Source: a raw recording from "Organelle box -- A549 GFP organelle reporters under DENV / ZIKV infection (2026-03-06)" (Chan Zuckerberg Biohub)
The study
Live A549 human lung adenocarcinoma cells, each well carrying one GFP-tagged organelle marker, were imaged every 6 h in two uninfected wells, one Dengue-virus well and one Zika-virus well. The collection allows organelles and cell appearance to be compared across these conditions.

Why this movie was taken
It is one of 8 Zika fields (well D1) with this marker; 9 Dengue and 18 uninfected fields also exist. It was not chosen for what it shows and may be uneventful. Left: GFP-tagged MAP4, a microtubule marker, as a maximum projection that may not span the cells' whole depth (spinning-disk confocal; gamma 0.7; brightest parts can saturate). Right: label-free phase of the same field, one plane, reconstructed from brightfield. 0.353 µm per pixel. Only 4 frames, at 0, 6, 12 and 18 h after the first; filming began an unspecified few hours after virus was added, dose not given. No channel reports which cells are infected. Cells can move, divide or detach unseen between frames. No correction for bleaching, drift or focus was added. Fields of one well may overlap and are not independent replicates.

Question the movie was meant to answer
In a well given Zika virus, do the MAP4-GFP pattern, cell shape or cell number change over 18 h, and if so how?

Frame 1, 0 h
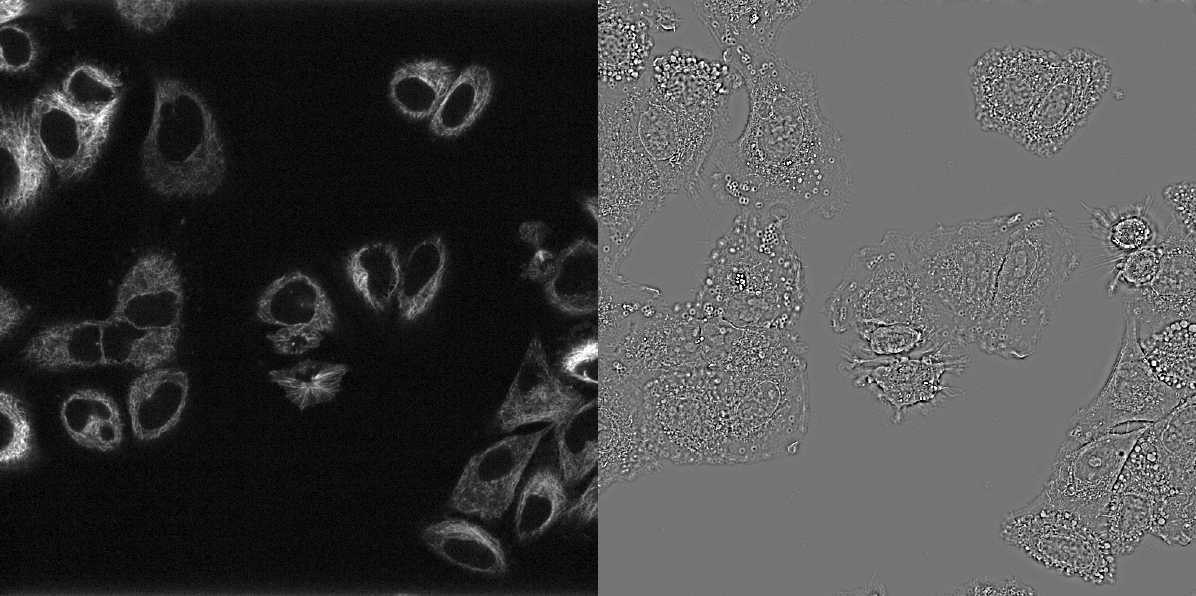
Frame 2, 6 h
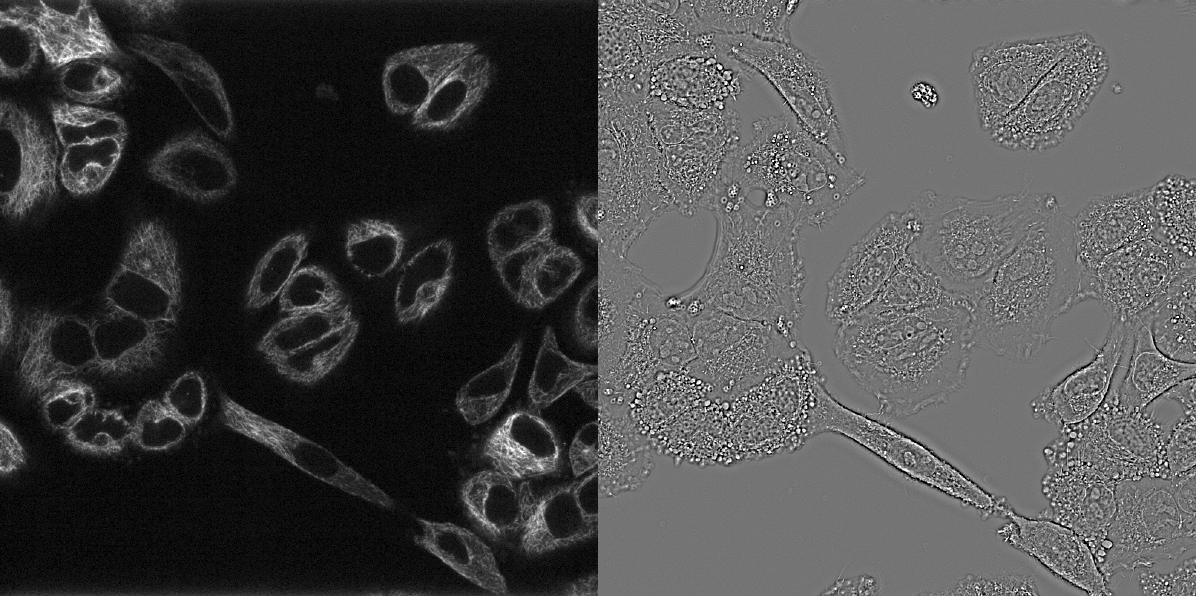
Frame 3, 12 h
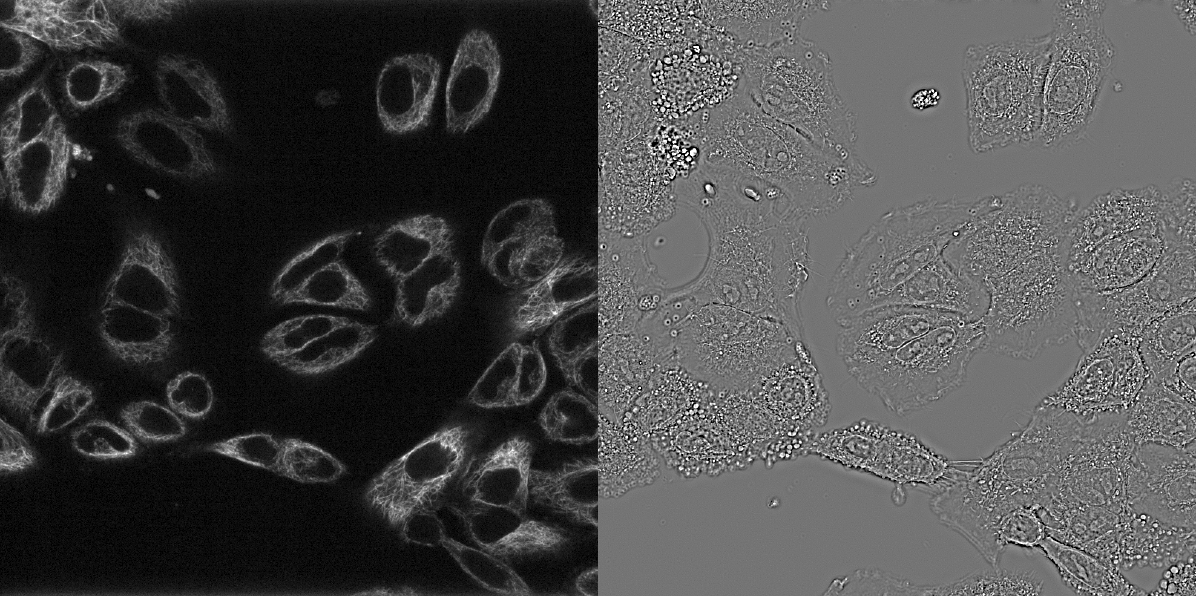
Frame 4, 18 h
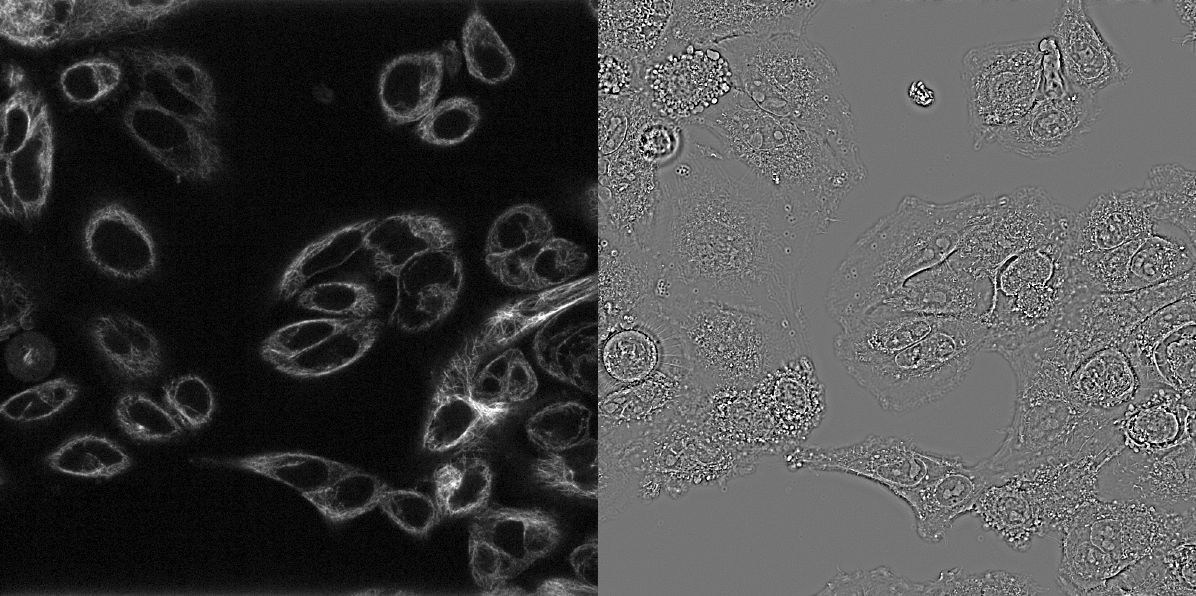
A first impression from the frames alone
A MAP4 patch beside a nucleus appears to enlarge over 12 h, ending as a coiled whorl beside a large, sharply rimmed MAP4-poor area. At 6 h a small dense MAP4 patch lies beside one nuclear area. At 12 h the nuclear area curves around a larger patch. At 18 h a loose coil sits beside a large rounded MAP4-poor area bounded by a thin filament shell, and phase shows a sharp-rimmed round body there. A growing juxtanuclear compartment that deforms the nucleus would fit the microtubule cage reported around Zika replication sites in A549 cells. An engulfed or overlapping cell, a swollen vacuole or a centrosomal array would also fit. Cell identity across the 6 h gaps is inferred.

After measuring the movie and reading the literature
Microtubule patch beside one nucleus, cause unknown
In one lung cell from a Zika-treated well (1 cell, three frames), a microtubule-rich patch beside the nucleus seems to enlarge and loosen over 12 hours until the nucleus-sized dark area is sharply outlined inside a thin microtubule shell, but uninfected cells show similar nuclear dents and nothing here shows which cells are infected.

The test this claim most needs, a label for virus, DNA or membrane, does not exist in these movies, and the check for a Zika-specific pattern came out mostly against it.

What is seen concerns one cell. At 0 h it has a plain oval nucleus. At 6 h a MAP4 patch with a dim centre sits beside it, at 12 h the nucleus bends round a larger patch, and at 18 h the patch is an open coil. Hand-traced, it covers 70, 100 and 116 µm² while growing dimmer. These are single tracings of a maximum projection that may miss part of the cell's depth; overlap or a change of height could contribute, so growth in volume is untested. Identity across gaps is inferred from the stable pair.

One part needs correcting: the 'large' round area at 18 h is no larger than the nucleus before it, 175, 170, 193 and 158 µm². Its interior is granular, so it is most simply the nucleus, sharply outlined in phase, inside a thin MAP4 shell with a smooth crescent between.

A bent nucleus holding a MAP4-filled dent is ordinary here. Dents over 190 px occur in 19/352 MAP4-poor areas in three Zika fields and 22/258 in two uninfected ones. Sharp phase rims at 18 h first looked specific: 30/89 in Zika, 1/74 uninfected, 3/47 Dengue. But the grey cut was fixed after seeing the target, and phase texture itself is higher in the Zika fields. Scaling to field texture leaves 7/89, 2/74 and 0/47, with none in one Zika field; scaling to overall contrast leaves no excess. The scaling may remove real biology, but a Zika-specific sign is not established, and the Zika fields are one well.

The nearest paper opened reports replication vesicles at the centrosome with a microtubule cage surrounding them and the nucleus in Zika-infected A549 cells (PMC13288479). Bean-shaped nuclei in SNB19 and live growth of such compartments are also in print. The patch fits that picture, but equally an ordinary centrosomal region in a bent nucleus, or a cell wrapped by its neighbour. I give a juxtanuclear compartment followed by retraction about 40 %, of which a viral compartment about 25 %.

What remains is a single unlabelled example with a late outline. The dataset record reports nothing of it. Replicate wells, a preset cut and viral RNA, DNA and membrane labels would decide.

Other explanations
1. Ordinary centrosomal array in a bean-shaped nucleus, then unrelated rounding or shrinkage: about 30 %. For: equal or larger dents in uninfected cells. Against: dim-cored, loosening patch rather than a bright focus.
2. Cell-in-cell or overlap, the upper neighbour wrapping the cell: about 20 %. For: two-lobed inner body, clear crescent, outer MAP4 shell meeting the upper cell's border; other nested-looking figures in Zika fields (partly blind). Against: same pair and number of MAP4-poor areas from 0 to 18 h; no second membrane resolved.
3. Swollen vacuole as the round body: about 5 %. For: Zika vacuoles are reported. Against: size equals the earlier nuclear area; granular interior, unlike smooth vacuoles elsewhere. The crescent itself could be one.
4. Mitotic entry, or focus, depth or projection effect: about 5 %. Against: no spindle; mitotic cells here are round with diffuse MAP4. For: rim strength depends on phase contrast, which differs between fields.

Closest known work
Nearest: PMC13288479 (opened in passages): in A549 cells, Zika and West Nile replication vesicles cluster at the centrosome and a microtubule cage surrounds vesicles and nucleus; about 80 % of Zika-infected A549 asymmetric by 24 h. Same cell line, virus and geometry; fixed and stained there, MAP4-GFP live without viral label here. Left as new: only an unlabelled four-frame example with a late phase rim and cleft.
PMC8699624 (opened in passages): Zika viroplasm in SNB19, microtubules at core and surface, bean-shaped nucleus. Other cell line.
PMC10754076 (opened in passages): live growth and merging of Zika compartments beside the nucleus; ER marker.
PMC11891074 (review, opened in passages): cites Cortese 2017 for the microtubule cage; original not read.
PMC6971992 (review, opened in passages): cites Monel 2017 for Zika vacuoles; original not read.
PMC5505699 (opened in passages): mitotic entosis in adherent cancer lines; A549 not found in passages read.
PMC10907354, PMC7563411 (abstracts only): entosis.

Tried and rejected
Against the reading: 
- Indentation as a Zika marker: rejected; highest in uninfected well B1.
- Sharp rims as a Zika marker: not robust. Fixed cut, 18 h: separates at rim fractions 0.06 to 0.146 (e.g. 22/89 Zika, 0/74 uninfected, 0/47 Dengue at 0.10) but at 12 h for cut 0.08 only 14/84, 4/69, 2/43, and at 6 h 1/80, 3/46, 5/34, with uninfected and Dengue ahead. Scaled to overall phase contrast: no excess; at 0.12, Zika 12/23, 14/39, 12/27; uninfected 19/39, 5/35; Dengue 6/47 (that cut is lower, so it also admits mild edges). Scaled to median interior texture (2.86 times): 7/89, 2/74, 0/47; at 2.5 times 20/89, 8/74, 1/47; at 3.3 times none anywhere, the target included. Round areas only: 4/19, 7/24, 0/13 Zika; 1/28, 0/23 uninfected; 0/34 Dengue, so it failed in ZIKV7. Interior phase texture was higher in Zika at 18 h (17.6-18.2) than uninfected (13.4-14.0) and Dengue (16.5), which could be biology, cell height or focus. My earlier statement that global contrast did not explain the rims is withdrawn.
- Long rims per field: too noisy; main movie highest at 6 h.
- Shuffled review of 78 rim sites: 10 nested, all Zika at 18 h, but 50 of 78 sites were Zika and I recognised at least three.
- Near/far MAP4 ratio: target 1.50; main median 1.37 at 0 h to 1.40 at 18 h, others 1.28-1.41 falling to 1.02-1.19; main differs from the other Zika fields too, so not a Zika effect.
- Fixed-threshold segmentation of the target failed, hence hand tracing. Debris-based drift unreliable. Search for flavivirus with cell-in-cell: nothing relevant.

